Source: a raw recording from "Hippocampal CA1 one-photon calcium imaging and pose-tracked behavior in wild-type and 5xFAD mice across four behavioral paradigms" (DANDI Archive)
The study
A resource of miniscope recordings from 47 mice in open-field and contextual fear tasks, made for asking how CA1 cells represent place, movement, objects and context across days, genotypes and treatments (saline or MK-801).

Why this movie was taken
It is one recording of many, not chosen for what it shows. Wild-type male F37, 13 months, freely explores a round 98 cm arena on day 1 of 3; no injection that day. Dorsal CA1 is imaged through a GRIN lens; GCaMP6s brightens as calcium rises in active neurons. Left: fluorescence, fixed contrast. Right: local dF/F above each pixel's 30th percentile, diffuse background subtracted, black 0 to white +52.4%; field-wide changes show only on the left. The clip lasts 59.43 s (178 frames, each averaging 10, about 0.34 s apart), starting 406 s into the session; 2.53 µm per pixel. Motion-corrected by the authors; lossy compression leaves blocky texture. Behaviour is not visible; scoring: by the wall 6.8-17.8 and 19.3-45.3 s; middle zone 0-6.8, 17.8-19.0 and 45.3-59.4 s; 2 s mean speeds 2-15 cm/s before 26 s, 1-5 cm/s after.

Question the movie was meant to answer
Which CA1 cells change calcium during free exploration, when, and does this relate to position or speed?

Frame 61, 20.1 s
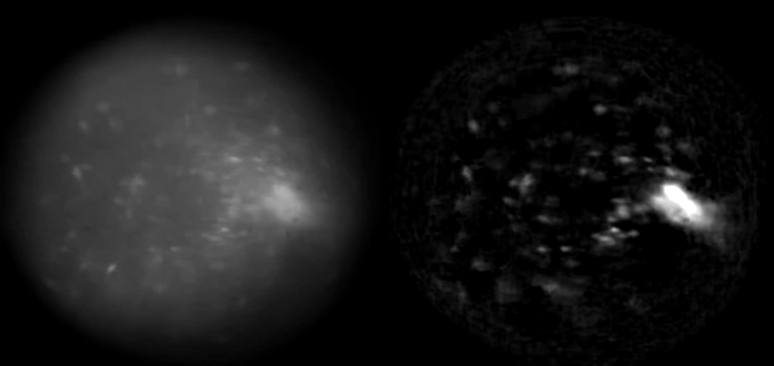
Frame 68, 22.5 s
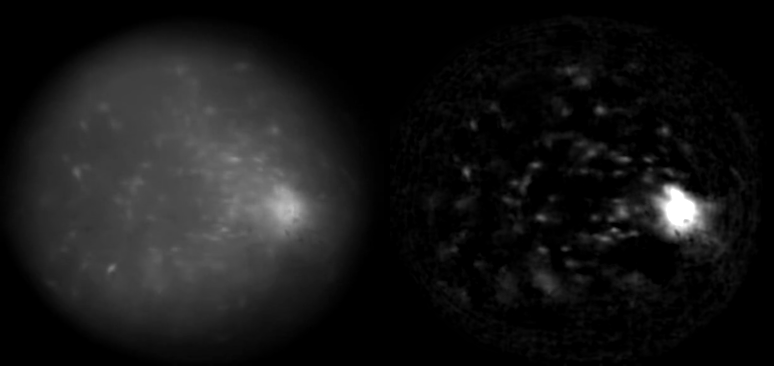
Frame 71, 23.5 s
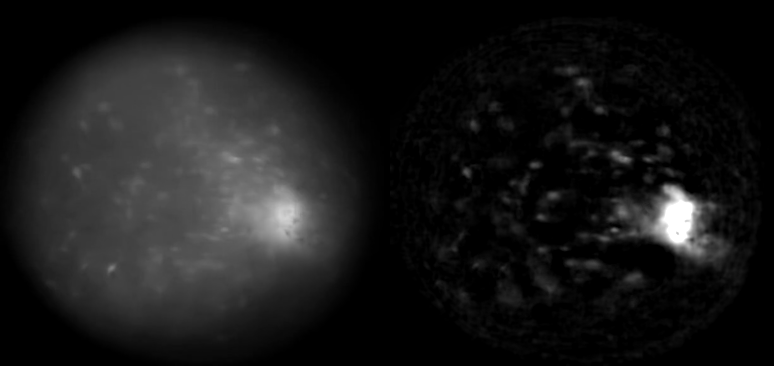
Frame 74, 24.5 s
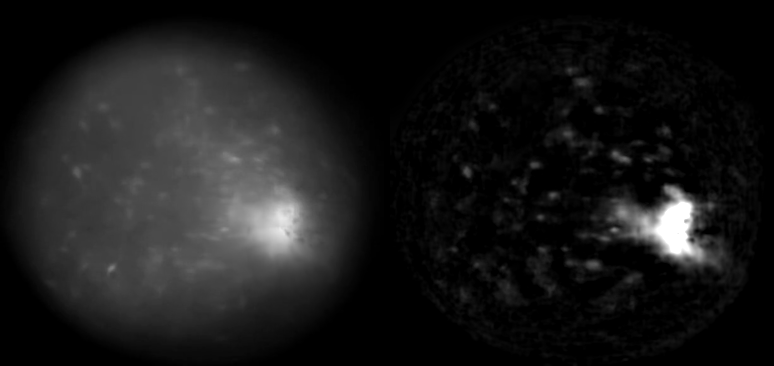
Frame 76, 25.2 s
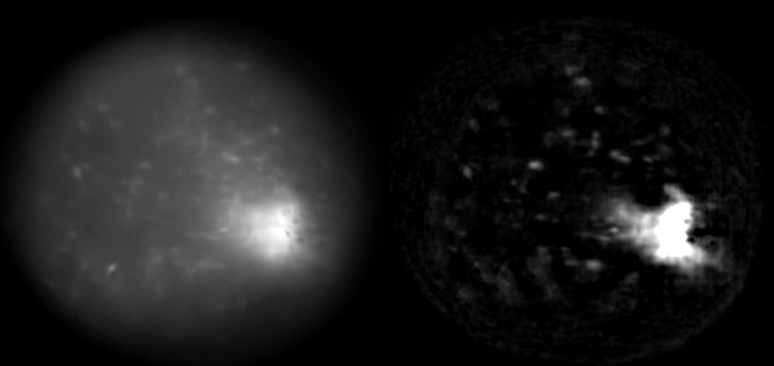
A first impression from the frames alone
A slow, confined calcium wave crosses CA1 in a freely moving wild-type mouse with no injection that day. Frames show a patch many somata wide that advances along the flank and inward over several seconds. It decays first where it lit first, and raw fluorescence moves in the same direction. The notes put the raw centre at roughly 100 µm in 5 s, about 20 µm/s. From other work, this is within the 5-25 µm/s of GCaMP-associated hippocampal microwaves (PMC11265795) and slower than most cortical spreading depolarization (PMC5602748). The background mentions no such event, and it would contaminate place or speed tuning in the affected cells. Expression artefact, local hyperexcitability or an abortive depolarization are all inferred candidates.

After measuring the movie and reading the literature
Slow calcium wave in a walking mouse's hippocampus
In one normal mouse walking freely, a bright patch of calcium about 0.2 mm across crept through the hippocampus for about 15 seconds on one day and a smaller one did so two days later, while two of four other mice had large patches that hardly travelled; the sensor virus is a likely but untested cause, as a published study reported similar waves.

The cause was not tested: there is no electrical recording, low-expression control or injection date. And ordered travel repeated in only one mouse.

In that mouse, a wild-type male walking in an arena, a patch of CA1 brightens at the outer flank of the bright cell cluster around 18 s, stalls at 21-23 s, jumps forward, peaks near 27 s and fades after 33 s. It is plain on raw fluorescence. Brightness rises more than threefold, an underestimate because the display clips. Tissue lit first fades first (pixel r = 0.83; 42 soma-scale spots, rho = 0.91). Landmarks shift under half a pixel while the patch centre moves about 65. Against a clean wave: the spots' onset gradient alone is not significant (p = 0.057), and a stationary patch explains 86% of the signal. Averaging 10 frames cannot create a 7 s onset order, but scatter may blend a few foci that ignite in turn.

The reader's 20 um/s fits the centre (10-28 um/s); the edge runs at 29-44 um/s, touching the slow end of spreading depolarization (33-150 um/s). Confinement, one-sided advance and normal local fluctuation afterwards argue against depolarization.

Large patches appear in 3 of 5 other movies: F37 again two days later, one other wild type and one 5xFAD. They are absent in two wild types at the standard threshold, though a looser one flags a few of their frames. Among five events with a visible start, two show clear ordered travel, both in F37. F34's first event is nearly simultaneous, its second is cut off, and the 5xFAD event swells in place. The two wild-type positives show that neither disease genotype nor an injection that day is required.

The nearest known result, which I opened, is PMC11265795: confined, slow, plateau-like CA1 microwaves after high-titre viral indicators, 200-300 um and 5-25 um/s. This dataset used the same nominal titre and GCaMP6s. They used the synapsin promoter and two-photon imaging, and left other promoters open. What remains new is small: a CAG vector, a one-photon miniscope and free movement, in one mouse for travel. Astrocytic and epileptiform versions are not excluded.

The record does not mention such events and I found no dataset paper. One minute per session gives no rate. Place, speed and genotype analyses should screen for these patches; whether the authors' curation already does so was not checked. Next: screen all 201 sessions at full rate against sensor level and time since injection, with field recording.

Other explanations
1. Local spreading depolarization (about 8%). FOR: edge speed touches the low end of 2-9 mm/min = 33-150 um/s (PMC5602748). AGAINST: under 0.1 mm2, one-sided, zone fluctuation equals outside right afterwards. No DC recording, so not excluded.

2. Focal epileptiform discharge or seizure edge (about 8%). FOR: dentate GCaMP6s can cause seizures (PMC10998915, abstract only); near-simultaneous patches in F34 and F06 fit a local burst better than a wave. AGAINST: no flashes or field-wide invasion at 0.34 s. Fast rhythm would be averaged out.

3. Astrocytic calcium wave (about 6%). FOR: CAG is not neuron-specific (established knowledge); slow and confined. AGAINST: soma- and process-like shapes appear as patches fade, which does not exclude glia.

4. Physiological ensemble or place activity (about 2%). AGAINST: contiguous tissue over 0.09 mm2, dF/F over 3, order set by tissue position. It began around the middle-to-wall zone change (17.8-19.3 s); one event cannot test coupling.

5. Imaging artefact (about 1%). AGAINST: landmarks stable, present unsubtracted.

A separate doubt on form: sequential ignition of a few foci, blurred by scatter, could look like continuous travel. The stall at 21-23 s and jump favour some of this; it is unresolved.

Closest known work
PMC11265795 (opened, most of Results and Discussion), nearest known: aberrant hippocampal Ca2+ microwaves. SAME: CA1, high-titre viral indicator including GCaMP6s, wild-type and disease-model mice, confined slow plateau waves, no post-wave depression. DIFFERS: synapsin promoter and two-photon there; AAV-DJ-CAG, one-photon miniscope, free movement, 12-13 month mice here. It says other promoters are not excluded. LEFT AS NEW: one mouse with travelling events on two days under CAG and one-photon, plus large near-stationary patches in two more.

PMC4770289 (opened, passages): kainate-evoked spreading calcium wave in CA1 of freely behaving mice, microendoscope. DIFFERS: drug-evoked, preceded by flashes, 218% global mean rise.

PMC5602748 (opened, passages): spreading depolarization 2-9 mm/min.

PMC8775446 (opened, passages): AAV-DJ-CAG sensors, 500 nl, CA1 miniscope; no waves in passages returned.

PMC10998915 (not opened, abstract): GCaMP6s in dentate gyrus induces seizures.

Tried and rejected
Tissue motion: rejected (landmarks 0.4 px). Subtraction or display: rejected for the event, accepted for right-panel rings. Averaging of 10 frames: a 0.34 s bin cannot make a 7 s onset order on the left panel, but hides faster rhythm. Depth projection and scatter: can widen the patch, speed the edge and blend separate foci; cannot easily give first-lit, first-faded order. Excerpting: one minute per session, so no rate or prevalence, and edges cut two events. Drug effect: no injection that day. Disease as sole cause: two wild-type mice positive. Fixed hot spot in F37: fields align (r 0.79) and day-3 events overlap the day-1 zone by only 22% and 47%. Post-wave depression: not detected. Travel as a general feature across mice: tested in a check and rejected; my earlier reading of F34 as travelling was withdrawn. Soma-only onset fit: inconclusive (p 0.057). Brightness link: hint only.

